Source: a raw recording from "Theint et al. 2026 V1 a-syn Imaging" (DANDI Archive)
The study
The authors inject primary visual cortex (V1) of Thy1-jRGECO1a mice with alpha-synuclein pre-formed fibrils, which seed aggregates, or a control solution, then image awake mice through a cranial window over months. They ask how this pathology affects spontaneous and visually evoked neuronal activity.

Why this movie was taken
It is one of many recordings in the collection, not chosen for what it shows. The mouse is awake and head-fixed, 5 months after injection; the file does not say which injection. Two-photon imaging of upper-layer V1 (depth not given) shows jRGECO1a, a red calcium indicator that brightens when neurons and their processes fire; it does not report aggregates. Left: fluorescence. Right: dF/F against each pixel's 30th percentile, 0% black to +86% white; faint flicker is photon noise. By protocol, gratings drifting in one of 8 directions appear for 1 s, with 3 s of gray between; onsets and directions are not in the file. Frames average 4 raw frames (10 Hz), 0.4 s apart, 0 to 59.6 s, from a longer recording. Pixels 1.1 µm. Frames were rigidly aligned and smoothed; depth motion and bleaching are uncorrected. The view may be rotated or mirrored.

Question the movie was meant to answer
Which cells or processes, if any, change in calcium signal during grating viewing, and when and where?

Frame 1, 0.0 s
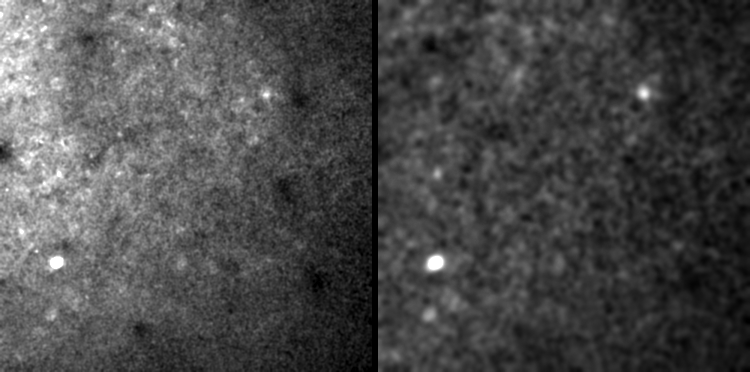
This is the upper-layer visual cortex of an awake mouse, where excitatory neurons sit in a dense mesh of dendrites and axons. In Thy1 lines the indicator is carried mainly by a subset of pyramidal neurons. When such a cell spikes, voltage-gated channels admit calcium, jRGECO1a binds it and brightens within tens of milliseconds, then fades as calcium is pumped out; in Thy1-jRGECO1a V1 cells under anesthesia, half of the signal is lost in 0.11 to 0.18 s (PMC6181368). In mouse V1, many neurons prefer particular drift directions, so each grating should recruit a sparse subset, while running and arousal can also drive firing. The experiment asks whether alpha-synuclein seeding alters this activity; this animal's injection is unknown.

Somatic activity is sparse at this moment. One compact, probably somatic structure is far above its own baseline, saturating the dF/F display, so it is probably firing a burst. A small spot far across the field is also clearly raised and may be a dendrite or the edge of a soma; a fainter, rounder body near the active cell is slightly raised. The surrounding neuropil is not quiet: it lies roughly 15 to 20% above baseline across the field, which suggests diffuse input, although motion in depth could also brighten it. Dark gaps in the fluorescence are probably vessels or unlabelled cell bodies. One frame cannot show whether a grating is on or the cell is responding to it.

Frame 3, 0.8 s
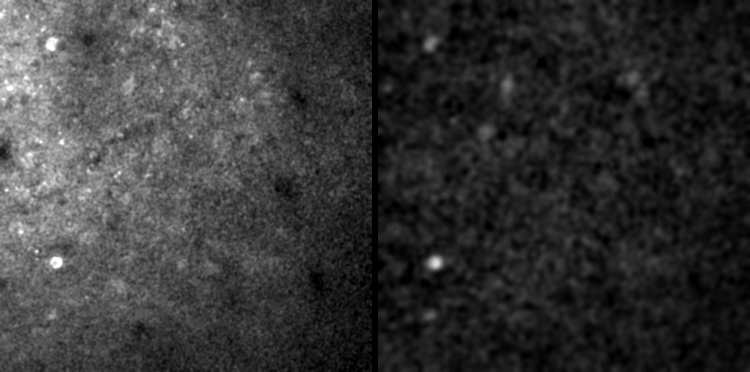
The active neuron is now winding down: its jRGECO1a signal saturates the dF/F display at 0.0 and 0.4 s, then drops below saturation by 0.8 s but stays well above baseline, so it is probably still spiking at a lower rate. Its fluorescence now resolves into a ring about the size of a soma, as expected if the indicator fills cytoplasm but not the nucleus, which supports calling it a cell body.

Other cells take brief, separate turns. The distant spot gains a brighter neighbour at 0.4 s, and both are only faintly raised by 0.8 s, when a different cell near the opposite edge of the field appears. These probably reflect short spike bursts in different neurons, and the staggered timing gives no clear sign of one shared onset.

The neuropil also falls across the field, to about half its level at 0.0 s, together with the burster. The fine tissue texture holds steady, so waning diffuse input explains the dimming better than a shift in depth, though a small one could help reveal the new cell.

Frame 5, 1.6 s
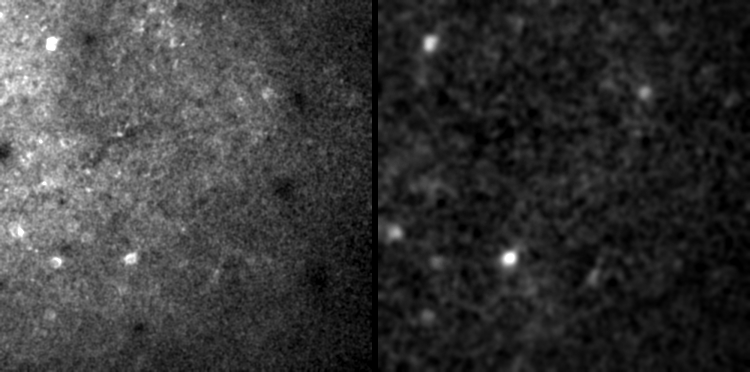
The active set of neurons is turning over. The first burster declines gradually and is only faintly raised by 1.6 s. That is slower than jRGECO1a decays in these mice, so its firing probably tapers off over about a second rather than stopping at once. The cell that appeared at 0.8 s near the opposite edge brightens further by 1.2 s and stays high, so it is probably still spiking.

A silent neuron between the first burster and the field centre now fires: it emerges as a partial ring at 1.2 s and saturates the dF/F display by 1.6 s. A rise spread over two frames suggests several spikes building up calcium. By 1.6 s, a cell at the field edge, a small distant spot and a faint slender process, perhaps a dendrite, have also risen.

This loose cluster of onsets could be grating recruitment, but spontaneous firing fits equally. The neuropil barely rises with them, which argues against a strong field-wide drive; depth motion could still affect the faintest.

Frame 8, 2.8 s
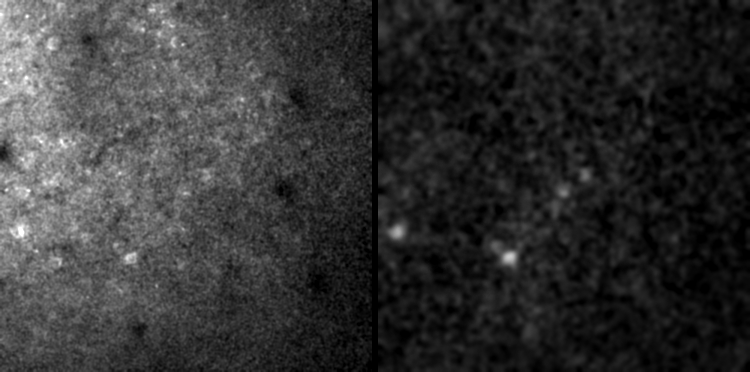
The central neuron is the one sustained responder: it stays saturated on the dF/F display through 2.4 s and is clearing calcium by 2.8 s. A single burst should already be fading by then, so it probably kept spiking for about a second. That would suit a 1 s grating, but spontaneous firing can last as long. A smaller body touching it is clear from 2.4 s and remains at 2.8 s, perhaps a neighbouring cell or a proximal dendrite.

Other activity is briefer. The cell near the opposite edge loses more than half its signal by 2.0 s, just as another edge cell and a low-lying soma peak; all three then fade. The edge cell raised at 1.6 s dims, then recovers by 2.8 s, suggesting renewed spiking. Two small structures nearer the field centre stay weakly active.

The neuropil rises slightly at 2.0 s, then falls. Halving within one 0.4 s frame is within reach of jRGECO1a in these mice, so these swings can be real firing that stops; a shared stimulus onset remains unproven.

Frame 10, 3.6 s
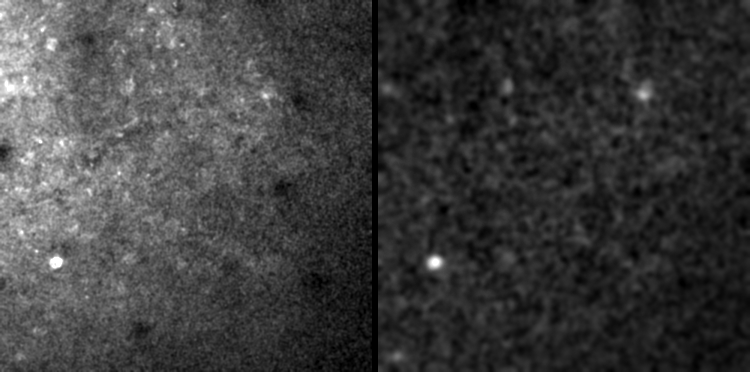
The active set turns over again, and a neuron that seems to be the first burster fires a second time. It is only faintly raised at 3.2 s and saturates the dF/F display by 3.6 s, so spikes are probably adding calcium faster than the cell can clear it. Its ring now looks like a filled disc, probably because the signal saturates the display.

Meanwhile the central neuron clears its calcium and is low by 3.6 s, as are the edge cell and the two small structures, so their firing has probably stopped or slowed. The distant spot that was bright at 0.0 s is active again, peaking at 3.2 s, just before the first burster, and already fading, while a small elongated structure and two faint edge spots first stand out at 3.6 s.

The two bursts of the first cell lie roughly one 4 s grating cycle apart, and the distant spot shares both, but two events cannot establish stimulus locking. The neuropil also rises slightly across the field while the tissue texture stays steady, so diffuse input is the simpler reading.

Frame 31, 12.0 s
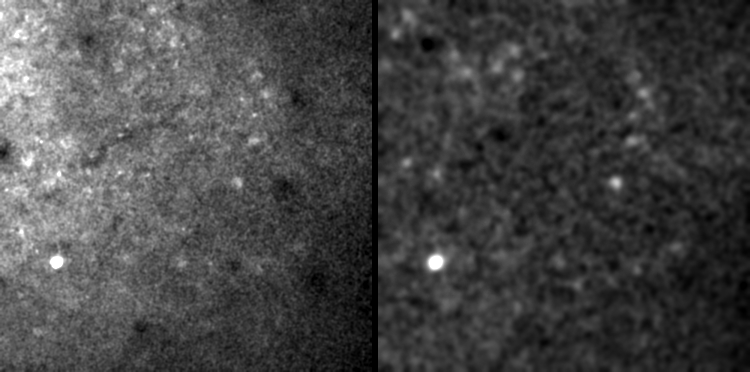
A neuron that appears to be the first burster keeps firing in separate bouts. A new bout starts at 7.6 s and stays strong to 8.8 s, is nearly cleared by 9.6 s and absent by 10.8 s; the signal then recovers faintly at 11.2 s and saturates at 11.6 and 12.0 s. Onsets at 3.6, 7.6 and 11.6 s are 4 s apart, matching the grating cycle and strengthening the case for stimulus locking. However, a direction-tuned cell should not respond equally to every direction, and onsets are unknown, so rhythmic arousal or intrinsic bursting remains possible. A weaker rise near 5.6 s falls between bouts.

The latest bout coincides with a neuropil rise across the field, starting at 11.2 s, peaking near 22% at 11.6 s and partly falling by 12.0 s, which suggests shared input; a smaller neuropil rise came at 7.6 s. A distant cell leads, peaking at 11.2 s, and its close neighbour, the distant spot of 0.0 and 3.2 s, peaks with the burster at 11.6 s. Another soma beyond the field centre appears at 12.0 s. But one formerly bright structure is below baseline from 11.2 s, so it may have left focus or gone silent.

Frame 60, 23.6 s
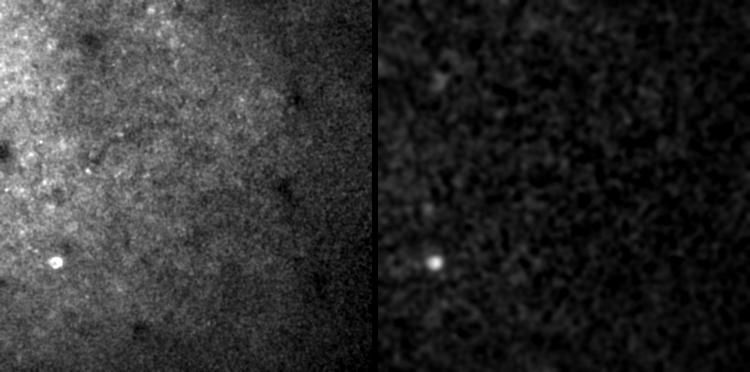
The first burster still fires in bouts while most of the population is quiet. It is active from 15.6 to 16.4 s in a weaker bout, from 19.6 to 20.4 s in a stronger one that is almost cleared by 20.8 s, and again strongly by 23.6 s, with a small extra rise at 21.6 s. The onsets at 15.6, 19.6 and 23.6 s continue the 4 s spacing from 3.6 s, which strengthens the case that gratings drive it. Bouts that recur this often would suggest broad tuning, or perhaps a response to stimulus onset, but arousal or intrinsic rhythm is not excluded.

Two other structures peak at 21.6 s together with the burster's small mid-cycle rise. Such a joint event between bouts could be spontaneous network firing, or a depth shift bringing all three nearer to focus; one appears to be the structure that fell below baseline around 12 s. The distant cell that led at 11.2 s fires strongly at 14.8 s, out of step with the burster. A pair nearer the centre brightens only at 20.4 s, too briefly to be secure.

The neuropil stays well below its 12.0 s level, rising only 2 to 5% with each bout, so a strong field-wide rise does not accompany every one.

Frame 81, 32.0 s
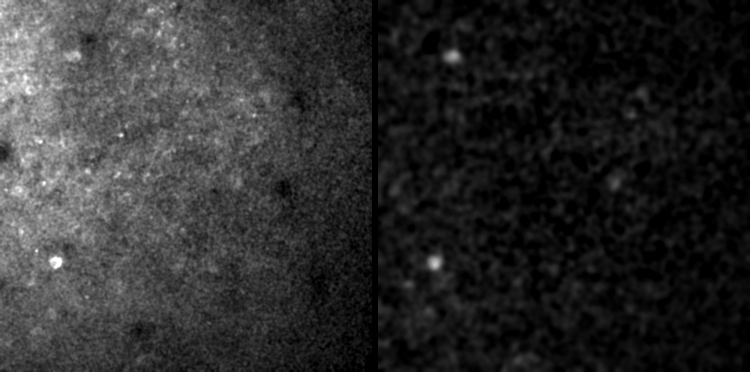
The first burster fires twice more, in step with the earlier bouts. It saturates at 27.6 s and fades through 28.4 s, stays near baseline from 28.8 to 30.8 s, is faintly raised at 31.2 s, saturated at 31.6 s and already clearing calcium by 32.0 s. Its dim ring stays visible through much of the gap, so the burst is probably real firing rather than the cell moving into focus. The 27.6 and 31.6 s peaks are further whole multiples of 4 s after 3.6 s, which strengthens the case for grating locking, though onsets remain unknown.

The neuropil rises with both bouts and is low at 30.4 and 30.8 s, consistent with shared input. The distant spot that shared earlier bouts also rises at 27.6 s, then builds from 30.8 s to peak with the burster at 31.6 s, so it may follow the same drive. Another distant cell appears at 31.6 s and brightens slightly by 32.0 s.

Other activity is out of step: an edge cell is active at 29.2 and 29.6 s, and a low-lying soma dips at 28.8 s before returning at 29.2 s. The dip is not too fast for jRGECO1a, so separate spike volleys or a focus flicker would both fit.

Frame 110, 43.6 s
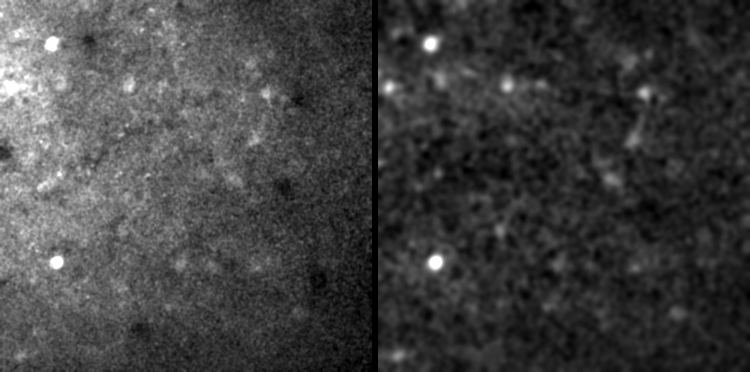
The first burster completes more cycles in step with the earlier bouts. It fires from about 35.2 s, nearly a frame early, and again at 39.6 s, stays raised on a plateau to 40.8 s, which implies continued spiking, is near baseline from 42.0 to 42.8 s, recovers a faint ring at 43.2 s and saturates the dF/F display at 43.6 s, exactly 40 s after the 3.6 s rise. A small extra rise near 38.0 s falls between bouts. The neuropil rises with each bout, most at 43.6 s, by about 12%, which fits shared input, perhaps a grating, though onsets remain unknown.

From about 40 s a different set of cells stands out together. A second cell, distinct from the one active near it at 32.0 s, stays bright and mostly saturated, while a tapered soma, probably pyramidal, and another across the field also stay raised. The fine texture of the surrounding tissue changes as well, becoming distinct by 40.8 s and holding its new pattern through 43.6 s. A sustained depth shift therefore probably brought these cells into better focus, although a period of raised firing could add to it.

Several weaker cells and a slender process join at 43.6 s. Some may be recruited with the neuropil, but the texture changes most sharply at that moment, so depth motion probably contributes.

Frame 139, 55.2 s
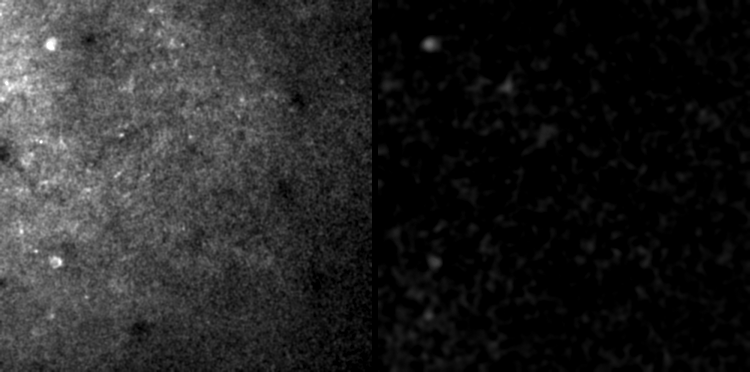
The group of cells that stood out together from 40 s fades together between 44.8 and 46.0 s, as the tissue texture returns to its earlier pattern, so the focal plane has probably moved back. The first burster keeps its rhythm through this. It fires modestly at 47.6 and 48.0 s and again at 51.6 and 52.0 s, is back near baseline by 52.4 s, and shows only a faint recovering ring at 55.2 s. Both bouts fall on 4 s steps after the 43.6 s burst, and the return at 55.2 s matches the faint rises that preceded earlier peaks, so rhythmic drive, perhaps by gratings, remains likely. Both rises are smaller than at 43.6 s, though the dimmer field exaggerates this on the dF/F display. The loss within 0.4 s after 52.0 s is what fast jRGECO1a decay in Thy1 mice allows once spiking stops.

The cell far across the field that was saturated into 43.6 s now keeps different timing: it is near baseline at 52.4 s, rises at 54.0 s, peaks at 54.4 s and is still moderately raised at 55.2 s, probably from independent firing.

Nearly all other cells have gone quiet, and the neuropil lies well below its 43.6 s level, rising slightly with each bout. Weaker shared input is plausible, but bleaching or a focus change could also lower it.

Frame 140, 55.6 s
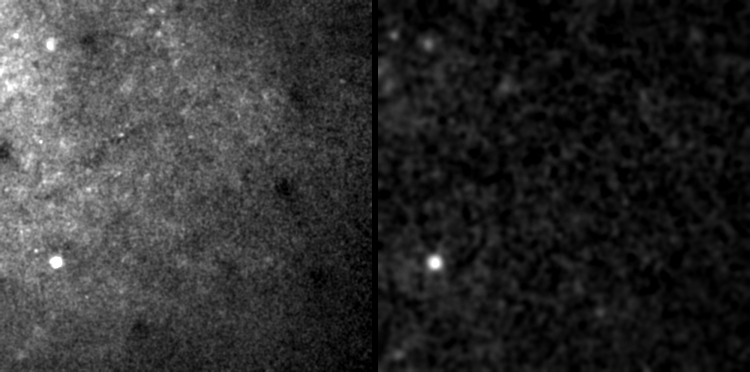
The first burster fires strongly again, returning to its 4 s rhythm at full strength after the weak bout at 51.6 s. Its jRGECO1a signal goes from a faint ring at 55.2 s to display saturation at 55.6 s, so a rapid volley of spikes probably loaded the soma with calcium. This rise falls 52 s, or thirteen 4 s steps, after the one at 3.6 s. That precision favours grating timing over arousal or loose intrinsic bursting, although onsets are still unknown. The uneven bout size could reflect direction preference, changing state or focus.

The neuropil rises with it by about 10%, consistent with shared input, but few somata join. The other active cell, far across the field, stands out less above its surroundings as it clears calcium, while a small spot beside it brightens. That cell's changed outline suggests a slight depth shift, which could explain the small spot and part of the neuropil rise, but probably not the burster's large jump.

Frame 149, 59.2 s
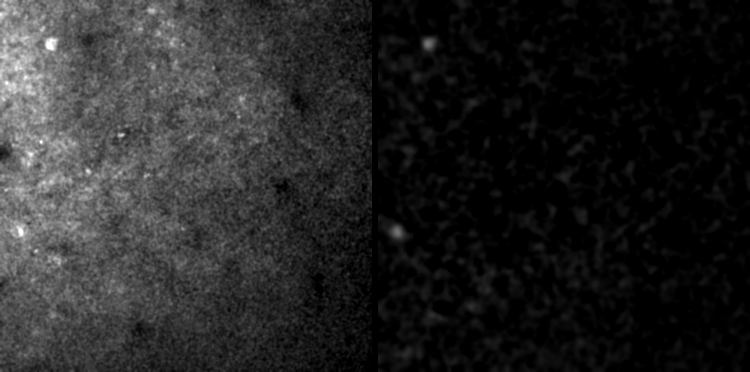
The first burster ends its bout and goes quiet, completing another on-off cycle. It saturates the dF/F display at 55.6 and 56.0 s, is almost cleared by 56.8 s and stays near baseline through 59.2 s. That fall takes under a second and is within reach of jRGECO1a in Thy1 mice, whose signal can halve in under 0.2 s (PMC6181368), and the cell's dim ring around a dark nucleus stays visible for much of it, so falling calcium is a better explanation than loss of focus.

Other neurons then take weaker turns while the burster is silent. A soma beyond it is active at 57.6 and 58.0 s and has faded by 59.2 s. An edge cell stands out at 58.0 s, dims through 58.8 s and is raised again at 59.2 s, while the distant cell also waxes and wanes. If the burster marks gratings, these cells are probably firing spontaneously during gray.

The neuropil sinks by 56.8 s and rises slightly at 59.2 s, perhaps from returning shared input, but the burster has barely begun to join it.

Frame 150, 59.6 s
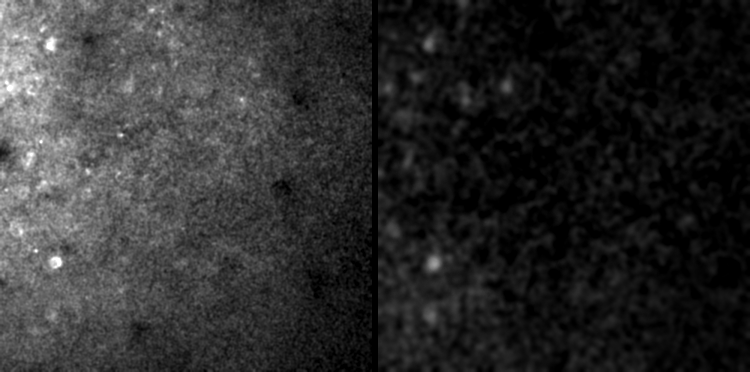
The first burster fires again on schedule, just after the neuropil began to recover. Its soma goes from a dim ring near baseline at 59.2 s to a bright ring at 59.6 s, so a spike volley has probably loaded its cytoplasm with calcium. This onset falls 56 s, or fourteen 4 s steps, after the 3.6 s rise, again favouring grating timing. The signal is still below saturation, and the movie ends before it shows whether the bout is weak or still building.

The neuropil rises by about 10%, and a soma beyond the burster and several weak structures across the field join, consistent with shared input. Meanwhile the edge cell dims by about a third, which falling calcium alone can explain. The weak recruits are seen in one frame only and remain uncertain.

Overall, this one neuron is the best candidate for a grating response, accompanied by variable neuropil rises; without onsets, stimulus locking stays unproven.

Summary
Thy1-driven jRGECO1a reports calcium that enters V1 neurons when they spike and fades as pumps clear it. Here, most neurons fire sparsely and irregularly, while one neuron fires rhythmically. It is bright at 0.0 s, then starts a new bout about every 4 s, fifteen in all, from 3.6 s to a last rise at 59.6 s; only the bout near 35.2 s comes about one frame early. Most bouts last about 0.8 to 1.6 s. The largest rise is at 11.6 s, with strong ones also at 7.6, 27.6, 43.6 and 55.6 s and weaker ones near 15.6, 47.6 and 51.6 s. Between bouts its dim ring usually persists, so firing explains its cycles better than movement through focus.

The neuropil rises with all fifteen bouts, usually by 2 to 10%, by 12% at 43.6 s and by 22% at 11.6 s. Other neurons take occasional turns. A central neuron is active from 1.2 to 3.2 s, and a distant cell peaks at 54.4 s. From 40 to about 45 s several cells stand out together while the tissue texture changes, so a depth shift probably revealed them. The field also dims by roughly a tenth over the minute, probably from bleaching or slow focus change.

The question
The movie answers this partly. One soma is the strong candidate for a grating response, and the neuropil around it follows the same 4 s rhythm on every cycle. A distant spot joins more weakly, most clearly at 0.0, 3.2, 11.6 and 43.6 s, and a few small structures follow faintly. The rhythm matches the protocol better than loose spontaneous bursting. Two recordings of this mouse before a black screen, a month later, show no comparable rhythm, whereas two other mice viewing gratings do, though not necessarily in this phase. Light leaking from the monitor is unlikely to be the cause, because the neuropil rise scales with local tissue brightness instead of adding equally everywhere; motion locked to the stimulus is not fully excluded. Without onsets, I cannot say whether the neuron responds to grating onset, motion or offset, or which direction it prefers. The movie also cannot show an effect of alpha-synuclein.

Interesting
First, bout size varies about twofold, which could be direction tuning over a broad response. It does not clearly repeat after 32 s, as eight directions in a fixed order would predict: 11.6 and 43.6 s are both strong, but 7.6 s is strong and 39.6 s is not. Random direction order, changing state or focus would all fit. Confidence in tuning is low. Aligning many trials to the stimulus log would test it.

Second, the neuropil rises on every bout, yet its size tracks bout size only loosely, and mainly through the one large event at 11.6 s. Shared visual input could set the timing while arousal sets the size. Confidence is high for the shared timing, low for the cause. Recording running and pupil size, subtracting neuropil and imaging several depths would separate these.

Third, small extra events near 5.6, 21.6 and 38 s fall between the neuron's main bouts. They could be spontaneous spikes or delayed responses. Confidence is low because focus varies. Gray-only recordings with volumetric motion correction would distinguish them.

